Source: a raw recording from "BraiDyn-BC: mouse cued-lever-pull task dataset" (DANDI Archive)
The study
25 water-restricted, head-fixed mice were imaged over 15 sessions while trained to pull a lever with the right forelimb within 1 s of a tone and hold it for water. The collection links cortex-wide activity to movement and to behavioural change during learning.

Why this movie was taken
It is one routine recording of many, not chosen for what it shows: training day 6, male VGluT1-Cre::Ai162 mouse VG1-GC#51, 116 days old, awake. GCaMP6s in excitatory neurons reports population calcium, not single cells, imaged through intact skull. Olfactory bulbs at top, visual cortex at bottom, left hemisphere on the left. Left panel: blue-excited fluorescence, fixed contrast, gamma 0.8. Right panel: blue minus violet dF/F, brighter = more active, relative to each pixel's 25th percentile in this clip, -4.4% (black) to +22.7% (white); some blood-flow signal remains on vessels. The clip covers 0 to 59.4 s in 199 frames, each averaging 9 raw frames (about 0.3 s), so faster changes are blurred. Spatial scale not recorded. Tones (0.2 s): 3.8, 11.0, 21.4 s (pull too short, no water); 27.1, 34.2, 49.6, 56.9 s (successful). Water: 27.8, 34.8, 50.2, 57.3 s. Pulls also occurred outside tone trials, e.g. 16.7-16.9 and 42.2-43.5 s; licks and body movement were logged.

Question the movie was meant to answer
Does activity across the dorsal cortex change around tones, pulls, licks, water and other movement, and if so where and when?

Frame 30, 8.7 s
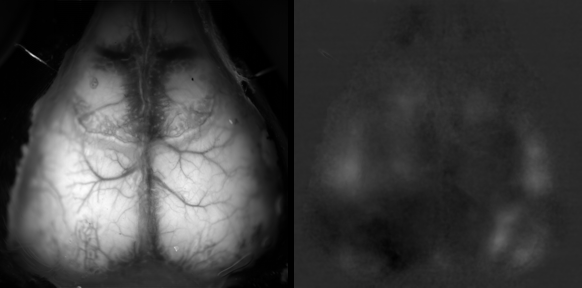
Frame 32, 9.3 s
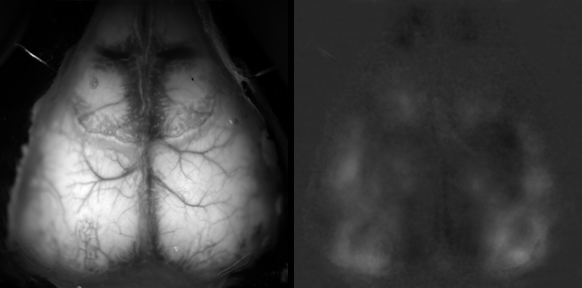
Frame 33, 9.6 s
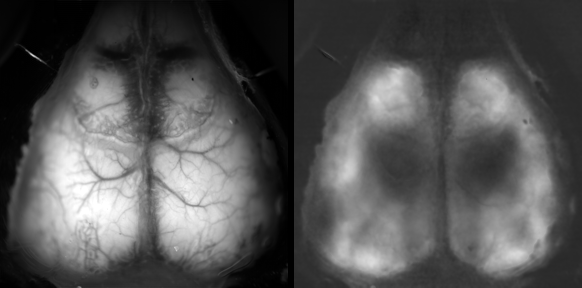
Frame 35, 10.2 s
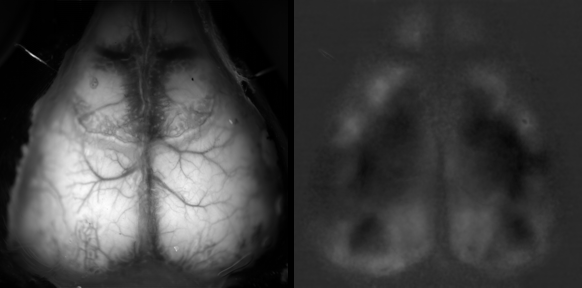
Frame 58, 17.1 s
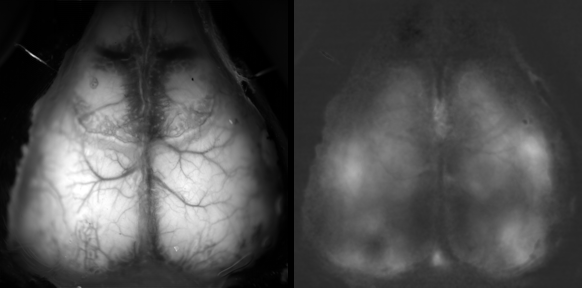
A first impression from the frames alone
A cortex-wide volley that spares limb-trunk cortex resembles a synchronous burst of the network already weakly active at rest. Seen: at 9.6 s frontal, lateral and posterior cortex jump together within one frame around two mirror-image dark limb-trunk areas, and most of it collapses by 10.2 s. A much weaker map with the same layout (paired frontal spots, lateral foci, visual patches, dark limb-trunk cortex) is visible in quiet periods at 8.4-9.3, 40.5, 47.4-48.3 and, partly, 33.9 s. Earlier notes report a similar limb-sparing volley in a rest recording and no tone, water, pull or lick here. Inference: the volley may be the quiet-state network discharging in synchrony, with limb-trunk cortex belonging to an opposing movement state. Brief bilateral epileptiform events are known from some other GCaMP6 lines, so an abnormal discharge is an alternative, as is an unlogged facial twitch.

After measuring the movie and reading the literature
Brief cortex-wide bursts that sometimes spare limb cortex
In one mouse, with no logged event at that moment, most of the cortical surface on both sides flashed for about half a second while the limb-sensing areas stayed flat; short flashes recur in its two other recordings and in one of three other mice, but only 6 of this mouse's 21 flashes clearly spare the limb areas.

What cannot be settled comes first: there is no LFP, face video, pupil or full-rate data here, so the cause is untested.

The burst itself is real. At 9.6 s the cortical mean rises from 1.2% to 8.1% in one 0.3 s frame, returns near 1% by 10.2 s and then dips. Frontal, lateral, visual and, less strongly, retrosplenial cortex join on both sides. Two mirror-image areas of limb-trunk somatosensory cortex change by under half a percentage point. They are not suppressed; they do not join. Visual cortex starts a frame early and retrosplenial peaks a frame late. Violet barely moves in most areas, except at one lateral edge.

Its width is 0.6 s, against at least 1.5 s for the seven other large peaks of the clip. Five of those seven go with pulls or licks and favour limb cortex; the other two do not. Its size is not exceptional.

Brief bursts recur in the same mouse, 16 in a minute of rest and 4 on day 13, and 11 times in #66. Of these 32, 31 fall outside logged pulls and licks; one coincides with a pull. None was seen in #109 or #124, but these had only 8 to 10 s without pulls or licks, so that says little. Limb sparing is a minority pattern: 6 of 21 brief events in #51, 1 of 11 in #66, and 1 of 18 slow events.

The reader proposed the quiet network firing in synchrony. For this event the map agrees, r = 0.68 with quiet and -0.26 with movement. For the class it is modest: 14 of 21 brief events are closer to quiet than to movement, and using each movie's own quiet map 14 of 21 brief and 7 of 18 slow events exceed r = 0.3, with four brief events negative. Low load is only a trend. Hence partly supported.

Averaging nine raw frames cannot shorten an event, so 0.6 s is an upper bound, but it can hide propagation and make areas look simultaneous. The 25th-percentile baseline shapes the quiet map, while event maps are differences. One-minute excerpts cannot give session rates.

Inference: a spontaneous burst of the low-movement state is likeliest, akin to known global wave events. An interictal-like event of the line is the serious rival; strong visual involvement and changing maps argue against it. A small facial movement remains possible. The source paper says its animals showed no signs of short, large events, citing a figure I could not see. Two of four mice here show a brief, large group. That does not show pathology, but is worth checking at full rate.

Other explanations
1. Interictal-like event of the transgenic line, about 30%. Needed test, not possible here: LFP or 30 Hz data. For: brief, large, bilateral, distinct group in prominence-width plots; at rest 16 in 60 s (0.27 Hz), gaps 1.2 s and more, compatible with published 0.1-0.5 Hz and about 0.5-1 s refractory period. Against: visual cortex is among the strongest areas, usually weak or absent in published events; maps vary although published shapes are stereotyped within a recording; amplitude overlaps slow events; the source authors report no such signs.
2. Small unlogged facial, whisker or eye movement, or startle, about 19%. Needed test, not possible here: face video. For: load is a 2 s mean; lateral cortex joins; one brief event coincides with a pull. Against: 5 of the 7 slow peaks here occur at pulls or licks and all 5 have limb cortex above the brain mean, while this event does not.
3. Artefact of light, motion, haemodynamics or display, about 3%. Against: flat limb areas beside bright ones, quiet surround, little violet change, repeats.

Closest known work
Nearest: PMC5604087 (Steinmetz 2017, opened): brief, large, bilaterally symmetric flashes in GCaMP6 lines, separable by prominence and width. Same: brevity, symmetry, extent, rate. Differs: mostly Emx1-Cre/Ai93; LFP-confirmed; strongest antero-laterally including somatosensory cortex, usually weak in visual cortex; Slc17a7-Cre;Ai95 0/7, Slc17a7;Camk2a;Ai93 1/5; Ai162 not in its tables; no limb sparing in passages read.
PMC5401891 (Shimaoka 2017, passages opened): global wave events over at least 50% of cortex form conserved patterns from anaesthesia to awakening. Same: extent, repertoire. Differs: voltage indicator, anaesthesia to waking, no limb sparing in passages read.
PMC6829116 (passages opened): human fMRI, discusses Matsui 2016 (not opened); conceptual only.
PMC11603655 (passages opened): resting mouse wide-field, a different indicator and question.
PMC6086366 (tried from memory as the Ai162 source): not in the collection.
Left as new: brief bursts counted in two VGluT1-Cre::Ai162 mice, with limb cortex spared in a minority.

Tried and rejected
Artefact: rejected. Tone drive in #66: rejected. Fixed event shape or constant limb sparing: rejected, 6 of 21 in #51 and 1 of 11 in #66; median limb/brain ratio of brief events 0.70 at rest, 0.43 on day 13, 0.14 here. Limb sparing unique to brief events: rejected, 1 of 18 slow events meets the criterion and two slow peaks here have low limb ratios (0.35, -0.18). Strong link to low load: not shown. Absence in #109 and #124 as proof of state dependence: rejected, too little quiet time. Baseline brightness as source of the quiet likeness: partial r 0.63, movement -0.19. First script failed on an import. Searches gave nothing closer and ran out.

